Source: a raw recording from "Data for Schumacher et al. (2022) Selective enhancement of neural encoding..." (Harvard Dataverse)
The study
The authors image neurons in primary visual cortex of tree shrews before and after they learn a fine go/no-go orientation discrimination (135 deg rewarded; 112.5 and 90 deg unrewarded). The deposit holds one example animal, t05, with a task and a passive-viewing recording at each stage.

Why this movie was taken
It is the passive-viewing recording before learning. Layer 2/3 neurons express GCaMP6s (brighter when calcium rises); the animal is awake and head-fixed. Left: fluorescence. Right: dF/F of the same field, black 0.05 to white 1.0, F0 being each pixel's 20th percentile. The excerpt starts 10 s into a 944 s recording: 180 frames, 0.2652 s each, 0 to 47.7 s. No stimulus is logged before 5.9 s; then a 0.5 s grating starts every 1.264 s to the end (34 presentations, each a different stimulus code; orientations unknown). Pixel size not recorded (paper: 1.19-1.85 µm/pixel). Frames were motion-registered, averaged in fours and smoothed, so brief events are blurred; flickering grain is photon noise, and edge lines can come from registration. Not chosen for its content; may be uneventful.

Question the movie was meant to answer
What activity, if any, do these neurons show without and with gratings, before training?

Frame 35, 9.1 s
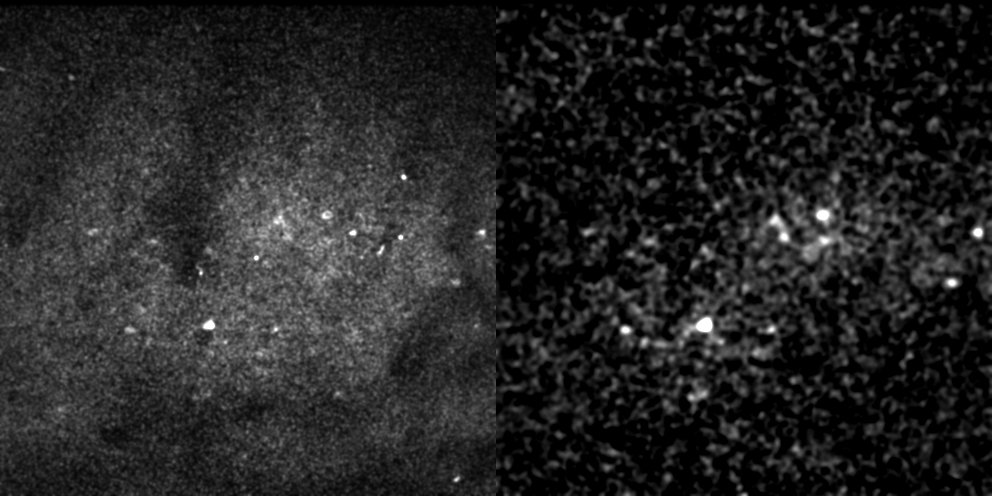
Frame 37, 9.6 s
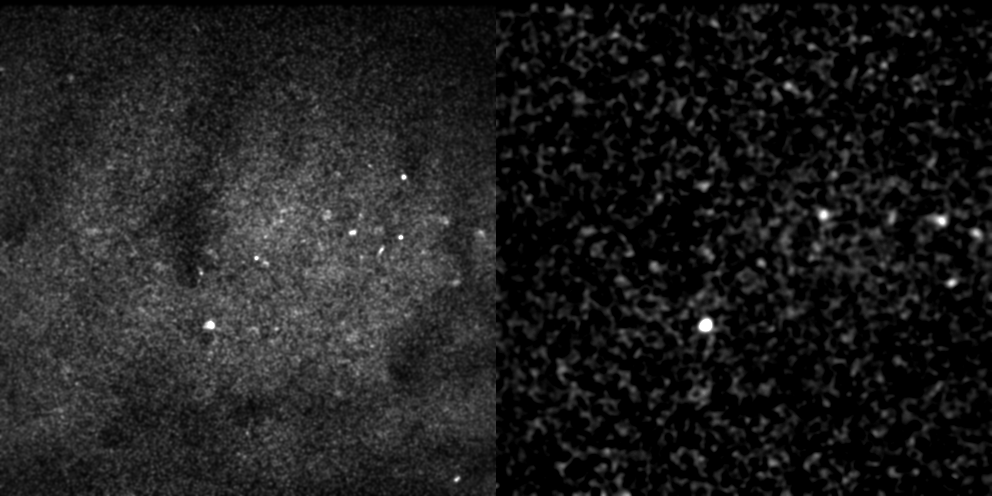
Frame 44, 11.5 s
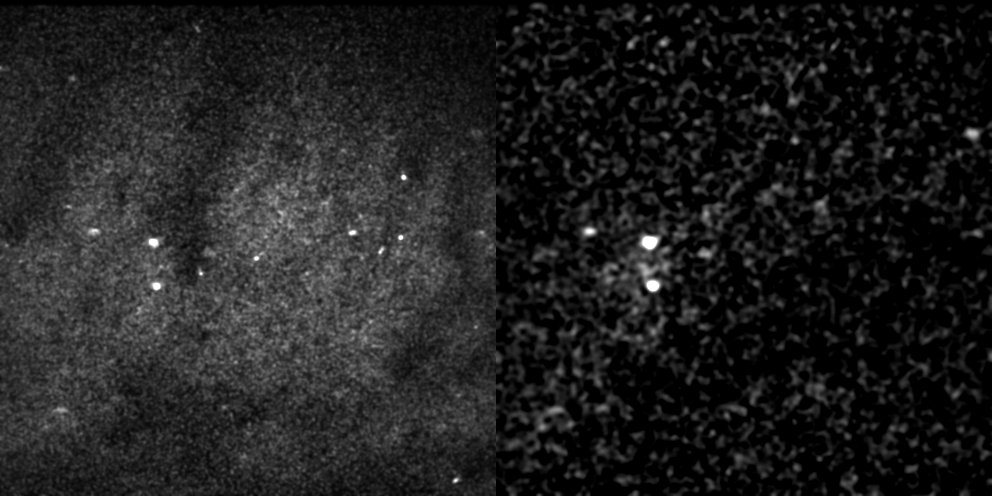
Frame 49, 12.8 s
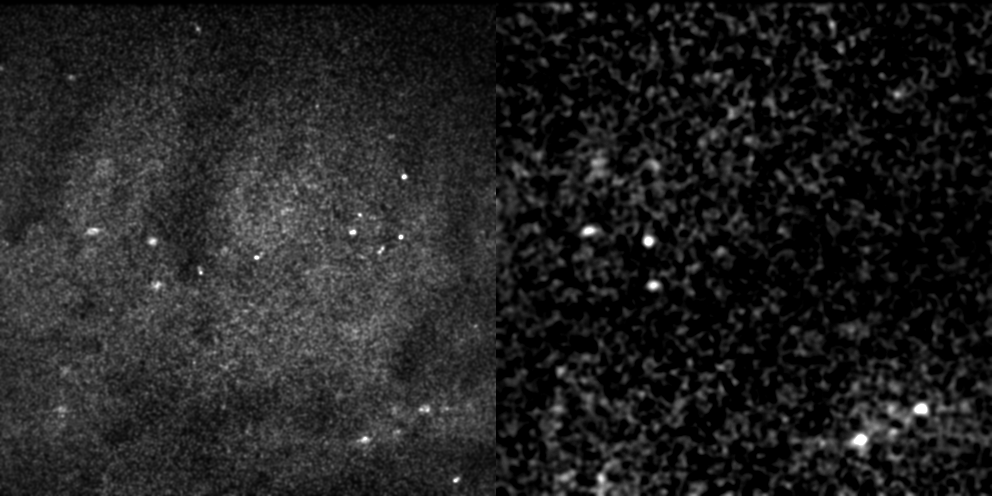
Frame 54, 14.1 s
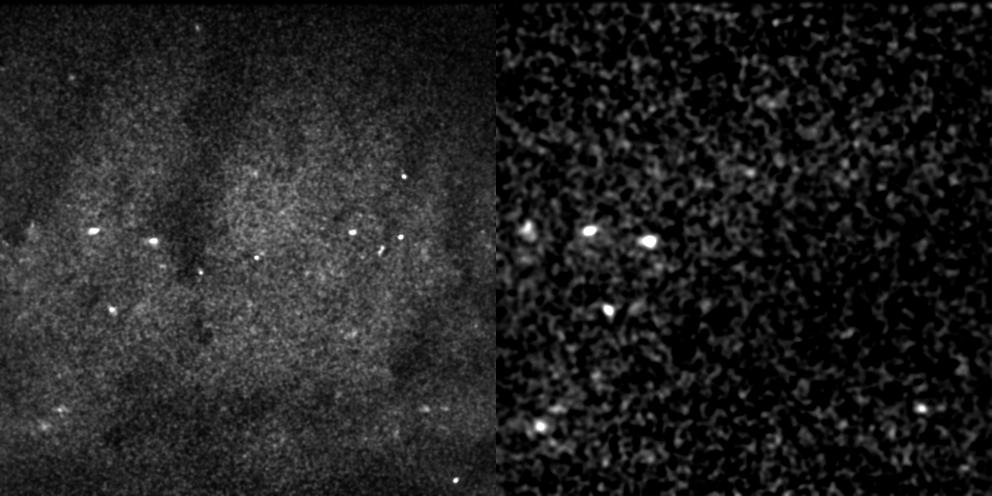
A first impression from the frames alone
Activity forms roughly parallel oblique bands, whose position shifts from grating to grating. Seen: different gratings light elongated strips with a similar slant. One runs through the tissue on the pair's side and the head of the vessel shadow (29.8, 44.8 s), one from the pair or third neuron to the far flank (9.1, 17.9, 22.9, 24.2 s), one through the long-active neuron to the flank (20.3, 38.1, 40.8, 42.1 s), and a patch lies in the far corner (12.8, 18.9 s). Somata and diffuse neuropil share the strip. Known: tree shrew V1 has an orientation map, and its horizontal connections are elongated along a map axis. Inference: the strips may be iso-orientation domains, or horizontal-axon territory, seen at cellular resolution in single presentations. The notes mention single bands but not their common slant or ordered displacement.

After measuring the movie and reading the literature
Gratings light parallel oblique bands in tree shrew V1
In this one awake tree shrew's visual cortex, most gratings light one or two slanted strips of tissue, and different gratings light neighbouring parallel strips in a repeating pattern, as would be expected from columns of neurons that prefer the same edge angle.

What cannot be tested comes first: the orientation behind each stimulus code is unknown, so neither 'orientation' nor the first reader's ordered displacement with orientation is shown. What can be tested is the geometry, and it holds.

Primary visual cortex of tree shrews groups neurons by preferred edge angle, so a grating should light some columns and leave neighbours dark. With somata masked, most presentations light a band rising to the right, sometimes with a second at the opposite corner. The best axis lies within 20 deg of 26 deg in 30 of 33 presentations before learning and 27 of 33 after; 53 of 66 also exceed pre-stimulus noise. Nine have another axis.

Processing is an unlikely source. Smoothing is isotropic, baseline brightness and vessel shadows run at 72-83 deg, undivided fluorescence changes keep the 26-27 deg axis, and pre-stimulus residuals lack it. Response amplitude does follow baseline brightness, so the visible ends and strength of a band should not be read literally. Subtracting each trial's baseline keeps axis and period but weakens the fit.

The pattern repeats across the field. Correlation across bands falls and then turns positive near 375 px, about 0.45-0.69 mm. Removing each trial's mean deepens the trough but is not needed for the return, and simulated single bands never give it. A second, phase-gradient estimate is longer, 620-660 px, and the conflict is unresolved. Two components carry about half the variance, and trials lie round a ring. Bright active somata, 50 per movie, agree with local neuropil to a median 16-22 deg of ring phase, against 90 by chance. Maps persist within a presentation and differ between presentations.

The recording after learning shows the same map, with coherence 0.89, and its possible blank has the weakest map. This is one animal: stability, not generality.

The best reading is iso-orientation columns in a banded stretch of the map. Retinotopic stripes should rotate with the grating, but cannot be excluded without stimulus files. Neither horizontal axons nor neuropil can be separated from out-of-focus cells.

The finding is expected. The nearest opened paper, PMC9524828, cites pinwheel maps in tree shrew V1 and banded maps at its area 17/18 border. The original tree shrew paper and the source paper could not be opened. What remains is practical: 48 s of unlabelled presentations recovers a banded layout that repeats across two recordings. Decoding the 73 codes over the full recordings would settle orientation order and pinwheels.

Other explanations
Vessel shadow, expression or low-F0 artefact (about 2%): baseline structure runs at 72-83 deg, and undivided delta-F keeps 26-27 deg. Against my reading: response amplitude follows baseline brightness (r = 0.79, 0.60), so apparent band ends and strength are partly set by expression and focus.
Processing artefact (about 1%): isotropic smoothing, frame averaging, per-pixel F0 and excerpting cannot create an oblique axis, and pre-stimulus residuals from the same pipeline lack it. Spatial-mean removal does deepen the trough, but the return survives without it. Scan or registration lines are not oblique.
Retinotopic image of the grating or its edge (about 7%): stripes should rotate with the grating, yet slant is shared, and a single patch would not return one period away. Not excluded without stimulus files or a retinotopic map; a V2-like periodic retinotopy would fit if the field were not V1.
Out-of-focus cells rather than neuropil (not separable): bands survive masking of 36-38% of pixels, but unseen cells in the same column would give the same map.
Horizontal-axon territory as sole cause (about 2%; may contribute to the first): nothing here isolates axons.
State waves (about 1%): maps are stable within a trial and specific to it.

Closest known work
Nearest opened: PMC9524828 (wallaby pinwheels). It cites tree shrew V1 as having pinwheel maps and says mixed radial-linear (banded) maps have been reported at the area 17/18 border in cat, ferret and tree shrew. Same: parallel bands. Differs: its own data are wallaby with known orientations. Left as new: only that the layout shows in single unlabelled presentations in an awake animal and repeats in a second recording.
PMC6793759 (Bosking et al. 1997, tree shrew map and horizontal connections): not available; known only from that citation and recall.
PMC9039279 (tree shrew retinotopy; opened): V1 retinotopy is smooth and V2 periodic; bears on the retinotopic rival.
PMC5519560 (mouse V1 neuropil; opened): neuropil is strongly visually driven, but the mouse has no orientation columns.
PMC3138194, PMC5350615: ids recalled, not available, untested.

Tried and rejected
Ordered displacement over time: not seen.
Spontaneous bands before stimuli: 1 of 2 movies, marginal, 18 frames each.
Pinwheel count: too coarse.
Single non-repeating band as explanation of the periodic return: rejected in 60 simulations per movie.
Phase-gradient period: disagrees with autocorrelation and plane-wave fits; perhaps biased by the uneven phase map, not resolved.
Learning effect: not tested; one animal and 33 unlabelled presentations per movie.

